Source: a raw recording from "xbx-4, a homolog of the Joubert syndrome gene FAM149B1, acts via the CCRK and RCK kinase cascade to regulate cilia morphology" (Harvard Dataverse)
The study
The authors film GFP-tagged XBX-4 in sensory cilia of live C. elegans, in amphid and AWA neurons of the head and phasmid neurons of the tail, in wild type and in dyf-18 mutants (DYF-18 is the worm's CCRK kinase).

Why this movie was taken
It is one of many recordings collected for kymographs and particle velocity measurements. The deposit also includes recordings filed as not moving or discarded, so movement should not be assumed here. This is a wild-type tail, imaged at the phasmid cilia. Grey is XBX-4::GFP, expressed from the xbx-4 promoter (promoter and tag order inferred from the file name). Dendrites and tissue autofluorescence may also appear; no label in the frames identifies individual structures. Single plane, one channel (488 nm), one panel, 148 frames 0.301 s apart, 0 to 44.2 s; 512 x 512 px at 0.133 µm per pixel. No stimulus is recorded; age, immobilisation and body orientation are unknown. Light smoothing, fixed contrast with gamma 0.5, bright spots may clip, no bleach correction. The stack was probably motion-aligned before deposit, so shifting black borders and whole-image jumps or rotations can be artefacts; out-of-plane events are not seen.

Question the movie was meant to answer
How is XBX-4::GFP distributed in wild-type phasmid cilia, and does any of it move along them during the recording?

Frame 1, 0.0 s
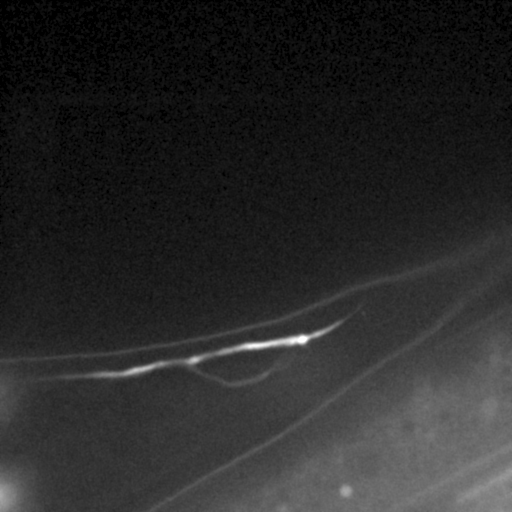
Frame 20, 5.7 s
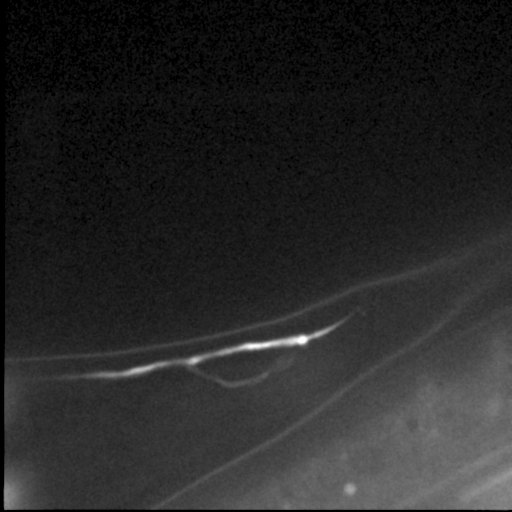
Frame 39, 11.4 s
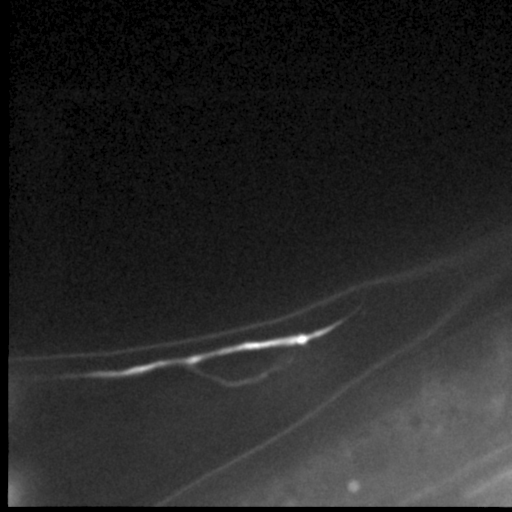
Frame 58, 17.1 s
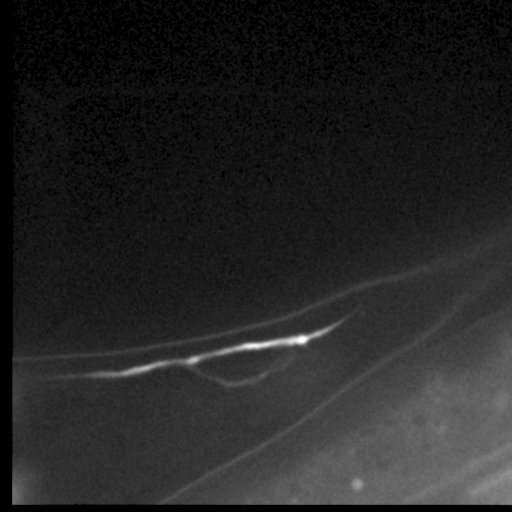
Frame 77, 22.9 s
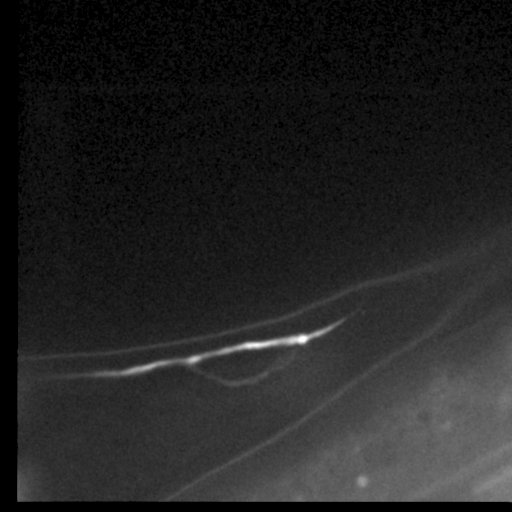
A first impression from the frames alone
A small fraction of XBX-4::GFP moves outward along the presumed cilium above a large resident pool. The notes record faint brightenings, roughly 6-14% above local signal, travelling outward at about 0.85-0.95 µm/s between about 4 and 15 s, while the basal spot, pre-basal stretch and branch-point peak hold their positions. From established work, this lies within the worm IFT speed range. The inference is that a minor part of this Joubert-related protein rides anterograde IFT trains. The tracks are weak, cannot be judged by eye on the contact sheets, and were not clearly reproduced in two other wild-type recordings according to the summary.

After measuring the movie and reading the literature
Joubert-linked protein XBX-4 travels outward along worm cilia
In some living worms (clearly 2 of 7 traced wild-type tail cilia, weakly a third), part of the Joubert-related protein XBX-4 moves outward at about 0.6-0.9 micrometres per second, the speed of known cilium cargo transport, and the authors' deposit already describes such movement.

No transport marker was imaged, so the test that would settle the mechanism cannot be run on these movies, and the size of the moving fraction was not measurable. What follows is about movement that is seen.

XBX-4, the worm relative of the Joubert syndrome protein FAM149B1, lines the tail sensory process, with a bright spot at the presumed ciliary base and a dimmer tapering stretch beyond it. The first reader suspected faint outward movement in that stretch. It is there. Over frames 1-80 the kymograph has one outward velocity peak at 0.9 µm/s (line correlation 0.30; shuffled-frame maximum 0.09) that background, dendrite and pre-basal strips lack. A stricter, direction-symmetric null agrees (excess 0.341; null 95% 0.064), also for frames 14-52. Streak brightness matches the reader's estimate.

Processing is an unlikely source. The signal comes from a single plane averaged across about 7 pixels; the peak survives without my registration or gamma correction, alignment drift is about nine times too slow, and removing lateral wobble changes little. Focus changes cannot be excluded directly.

Of seven traced wild-type cilia in four movies, two are clear (main, wt_209 lower at 0.62 µm/s), one is weaker (wt_222 upper at 0.66), and four do not show it. Some dendrites have directional excesses as large as or larger than the wt_222 one, so that case is suggestive only. Within the main movie, the segment nearest the base and the later frames are weak or contrary.

Outward direction, speed and position fit intraflagellar transport: published phasmid transport runs at 0.79 outward in the middle segment, 1.20 in the distal segment, 1.35 inward. This is inference. The main movie lacks the expected distal acceleration. Return traffic was not found there; weak inward trains would have been missed, stronger ones found. A possible inward stream in wt_209 is not secure in any third of the recording.

The 'small fraction above a large resident pool' is unsupported: closely packed trains also look steady, and bleaching experiments are needed.

One of two dyf-18 cilia shows a slow outward pattern near 0.24 µm/s, but its lateral position propagates alike and the other shows none. It is only a lead.

The finding is not new in kind. The deposit record says these movies were made to kymograph XBX-4::GFP movement in wild-type and dyf-18 cilia and to quantify velocities. The article could not be opened, so its values are uncompared. What this check adds is a controlled confirmation in this movie, and a caution about how often such movement can be seen.

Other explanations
1. Noise or selective reading: under 1% for the main movie (shuffled, direction-symmetric and background controls); not excluded for wt_222.
2. Alignment drift or fixed camera pattern: under 2%; image border moves about 19 px in 24 s, roughly 0.1 µm/s; same peak without my registration.
3. Cilium sway or a wave of focus: about 5%; removing lateral position leaves the peak, but focus changes cannot be measured in a single plane. Not excluded for dyf-18_187, where the lateral signal propagates too (0.242 at 0.3 µm/s).
4. Diffusion or membrane flow: about 4%; neither predicts a one-way fixed-speed ridge over several µm (inference).
5. Dendritic transport: about 4%; the ridge lies beyond the basal spot, but no label marks the base. Several dendrites have small INWARD excesses at -0.5 to -0.8 µm/s, unexplained.
6. XBX-4 rides a kinesin or other cargo rather than IFT trains proper: cannot be told apart without a second colour; counted within the main explanation.

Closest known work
Nearest paper opened: PMC3112216 (passages): DYRB-1::GFP IFT in phasmid cilia, 0.79 and 1.20 outward, -1.35 and -1.30 µm/s inward. Same: cilia, direction, speed range. Differs: a dynein light chain, with clear distal acceleration.
- PMC8692433 (Maurya and Sengupta 2021, the source): could not be opened. Its deposit record (read) covers the same protein, cilia and measurement. Nothing is left as new in kind; only the independent controls here are additional.
- PMC11043347 (opened, passages): single-molecule kinesin-2, IFT dynein and tubulin entering phasmid cilia; XBX-4 not in the passages read.
- PMC13126320 (opened, passages): behaviour of xbx-4 mutants; no transport in the passages read.
- PMC9391949 (opened, passages): XBX-4 regulates DYF-18; no XBX-4 movement in the passages read.
- PMC8500422 (opened): mammalian CCRK-BROMI; no match for FAM149B1 or XBX-4.
- PMC3555793 (read whole): MAK/MRK/MOK in mammalian cilia; IFT about 0.4 µm/s.

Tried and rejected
- My own first claim that movement 'clearly repeats in 2 of 3' other wild-type movies: narrowed to one clear and one weaker after the stricter null.
- Frame-shuffle null as sole test: too lenient, since several control dendrites exceed it.
- First pass on other movies without removing frame-wide flicker: spurious peaks at +/-3 µm/s, discarded.
- Straight-line event counts: do not separate directions at low thresholds, so no event frequency is claimed.
- Inward trends in dendrites (main -0.6 to -0.8, wt_222 upper -0.5, wt_223 lower -0.6) and small excesses in wt_222 lower (inward -1.5), wt_209 upper and wt_223 lower: reported, not interpreted.
- Mobile fraction from ripple amplitude: not valid.
- Montage of dyf-18_187 failed to display usefully.

